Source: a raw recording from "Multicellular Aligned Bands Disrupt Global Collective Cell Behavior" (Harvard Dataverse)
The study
The authors confine primary pig aortic valve interstitial cells to microcontact-printed circular collagen islands, nominally 400 µm across, on polyacrylamide gels of about 20 kPa, and study how the cells behave as a group. The cell type is inferred from the paper, as the files are unlabelled.

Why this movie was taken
It is one of several untreated islands in standard medium (DMEM, 10% FBS), imaged about daily; other experiments used shorter-interval time-lapse or calcium depletion. Grey is 10x phase contrast, about 1 µm per pixel (inferred); there is no fluorescent marker. The four frames are culture days 1 to 4, at 0.0, 27.4, 50.8 and 80.1 h; day 1 is about 24 h after seeding. Single cells cannot be followed between frames. The island was relocated and cropped at each visit, so position, focus and contrast vary; the black margin is outside the camera field. Each frame was divided by its smoothed background, then given one fixed contrast. Per the paper, medium was changed every 48 h and a caspase dye (not shown) was added before imaging.

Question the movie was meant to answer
How, if at all, does the organisation of cells confined to a circular island change between culture days 1 and 4?

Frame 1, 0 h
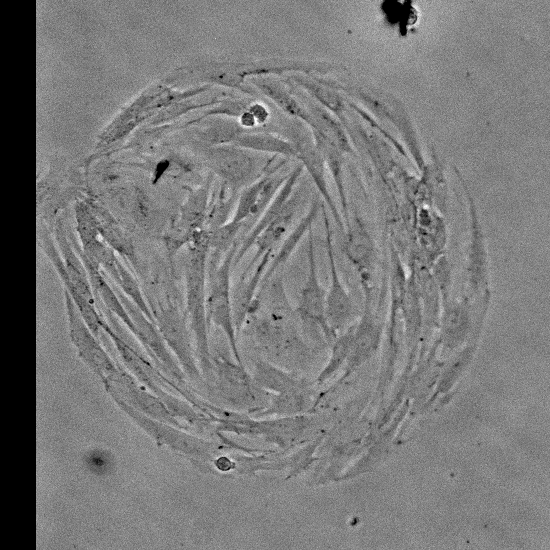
Valve interstitial cells are the fibroblast-like cells that maintain the matrix of the aortic valve leaflet. They grip collagen through integrins, pull on it with actomyosin stress fibres, and can couple to neighbours through cadherin junctions; in culture, many become more contractile, myofibroblast-like cells. Here the collagen disc limits where they can adhere, while the compliant gel lets them deform what they pull on. In other confined spindle-cell layers, cells align along the boundary and with each other, and traction is often highest near the edge. The experiment asks whether this collective order persists, spreads or breaks down as cells pull, migrate, divide or die.

About a day after seeding, the cells have already spread into a nearly continuous, thin layer. Elongated cells form a circumferential band several cells deep around much of the rim, so the boundary is probably already guiding their orientation. That order has not reached the whole interior, where slender cells run obliquely or across the disc among broader, flatter ones. On one flank, the band is interrupted where differently oriented cells converge and some extend beyond the circular outline. A few compact, rounded bodies could be dividing, dying or loosely attached cells; phase contrast alone cannot distinguish them.

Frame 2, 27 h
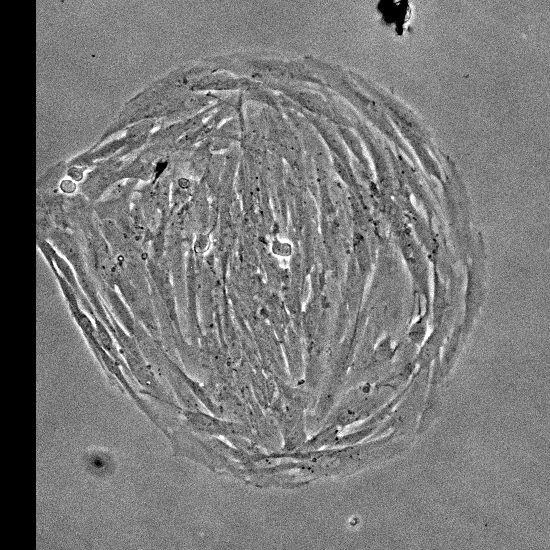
The cells have extended their order from the rim into the interior. The oblique, crossing cells of the first day have given way to a denser field of slender cells running roughly parallel from one side of the disc to the other, while a circumferential band persists around much of the rim. The two orientations meet mainly near opposite poles, where interior cells converge on the curved band. In other confined spindle-cell layers, crowding and mutual steric alignment, with the boundary bending the outer cells, produce a similar two-pole pattern; that is probably happening here. More, narrower cell outlines suggest proliferation, though elongation and sharper contrast could contribute.

On the flank where cells already overran the outline, they now converge into a tapering extension whose tip lies outside the camera field, and the adjoining edge has straightened and moved inward by up to about 20 µm. Contractile cells held at a few anchor points could produce this, although traction was not measured. The halo-rimmed round cells remain ambiguous between division and death.

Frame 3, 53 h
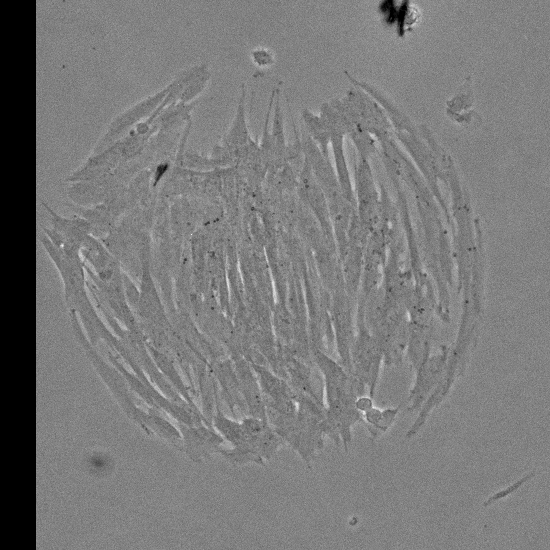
The layer is losing its hold where its two orientations met. At both poles the circumferential cells are largely gone, while the aligned interior persists, as do most of the flank bands, whose cells already run parallel to their edge. At one pole the margin has withdrawn by roughly a fifth of the disc's diameter, and tapered processes still reach toward the old rim, as expected of cells retracting from residual adhesions. The opposite pole is ragged and less withdrawn, with a few rounded cells beside it that could be dividing, dying or loosening. A smaller notch has opened on the flank beside the outgrowth, where differently oriented cells had also converged. Alignment thus survives while the boundary ring fails.

Probably, actomyosin tension along the parallel interior cells pulls hardest at their ends, where the crosswise rim cells resist poorly, until junctions or matrix adhesions give way. The notch lies away from those ends, so local misalignment or weak attachment may matter too. Cell death, collagen loss or shear from the medium change could contribute; daily images miss the sequence. A few isolated cells now sit outside the disc, shed, escaped or settled from elsewhere. The flank edge that had straightened now bows outward again, so its earlier pull-in was not a lasting contraction.

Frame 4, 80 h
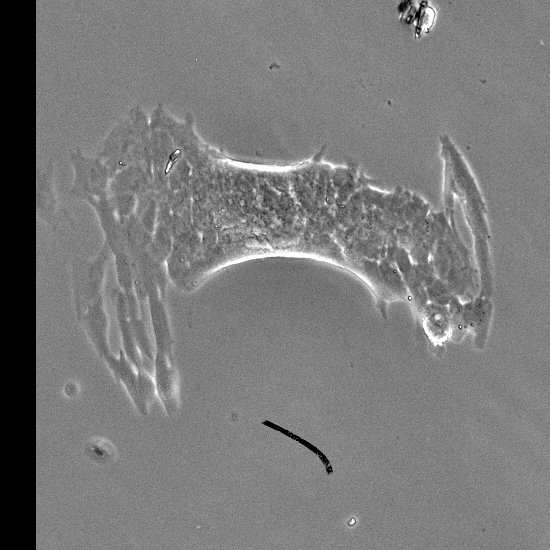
The sheet has contracted into a bridge between its two flanks, shortening mainly along the axis its interior cells had shared: it is now roughly 100 µm across at mid-bridge, and cells cover little more than half the area of the previous day. The pole that was ragged but barely withdrawn has now given way, its margin retreating by nearly half the disc's diameter. At the first pole the middle of the margin has moved only about 20 µm further, but the opening has widened, its shoulders toward both flanks falling back by about 40–90 µm. Smooth concave edges span the remaining anchors, as expected when cell tension pulls a free margin inward between fixed points.

The bridge cells are now compact and dense, suggesting a thicker layer, although contrast also rose at this visit in other islands. Their parallel alignment is much weaker, with some outlines still along the old axis. Elongated cells persist only in part of the flanks, as a tapering bundle on one side and a shortened strip, partly separated from the bridge, on the other. Probably, actomyosin contraction outlasted adhesion at the poles while cell-cell junctions held the sheet together; confined rat embryonic fibroblasts also retract and aggregate on soft substrates, a tendency that needs contractility and cell-cell adhesion (PMC8478414). Matrix loss or cell death could have helped, and some cells may have detached. Order thus spread inward, then gave way to anisotropic collapse, though the 29 h gap hides its speed.

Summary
Valve interstitial cells adhere to the collagen disc, pull through actomyosin and probably couple through cell-cell junctions, so the layer lasts only while its adhesions balance its tension. At 0 h, about a day after seeding, they formed a thin, nearly continuous sheet, with circumferential cells around much of the rim and mixed orientations inside. By 27 h the interior cells were slender and largely parallel, meeting the curved band near two opposite poles; crowding and mutual alignment probably drove this. By 51 h the rim cells at both poles were largely gone, one margin had retracted by about a fifth of the diameter, leaving tapered processes, and a smaller notch had opened on one flank, while the interior stayed aligned. By 80 h the second margin had withdrawn by nearly half the diameter, the first opening had widened, and compact cells formed an apparently thicker, concave-edged bridge, with elongated cells left in parts of the flanks. Contraction outlasting polar adhesion is the likeliest cause, but force, death and matrix loss were not measured.

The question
The movie answers clearly for this one island, at daily resolution: organisation changes strongly and does not settle. Circumferential order at the rim (0 h) is joined by parallel order across the interior (27 h). The rim then fails at both poles while the interior stays aligned (51 h), and the sheet collapses along its former alignment axis, with interior alignment much weakened (80 h). Order is therefore transient here, and its loss is directional. Full collapse is not the rule: three other untreated islands imaged at the same times also developed parallel interiors, but at 80 h they still covered most of their discs and stayed aligned, with gaps at their margins. The movie does not establish the mechanism, because force, junctions, proliferation and death are unmarked. Nor does it show how fast each retraction occurred, or why this island went further than the others.

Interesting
1. The largest early losses lay where parallel interior cells met crosswise rim cells. Such orientation mismatches may concentrate stress. Moderately confident of the location, since some other islands also opened near such sites, less of the cause. Map orientation and traction across many islands, and print ellipses to bias where the poles form.

2. Bridge cells became compact while some flank cells stayed elongated. Spindle shape may depend on adhesion and tension along the cell's axis, or the bridge may simply have become multilayered. Confident of the contrast in shape, unsure of the reason or the thickness. Confocal actin, nuclear and cadherin staining would separate these; laser cuts along the bright concave edges would test for tension there.

3. After 51 h the first pole's margin barely deepened at its middle but widened toward both flanks, while the other pole retreated far. The first margin's middle may have been held by the bridge's own balance of tension, or by firmer adhesions. Tentative, from one island. Short-interval imaging with traction measurement, collagen labelling and partial myosin inhibition would distinguish these.

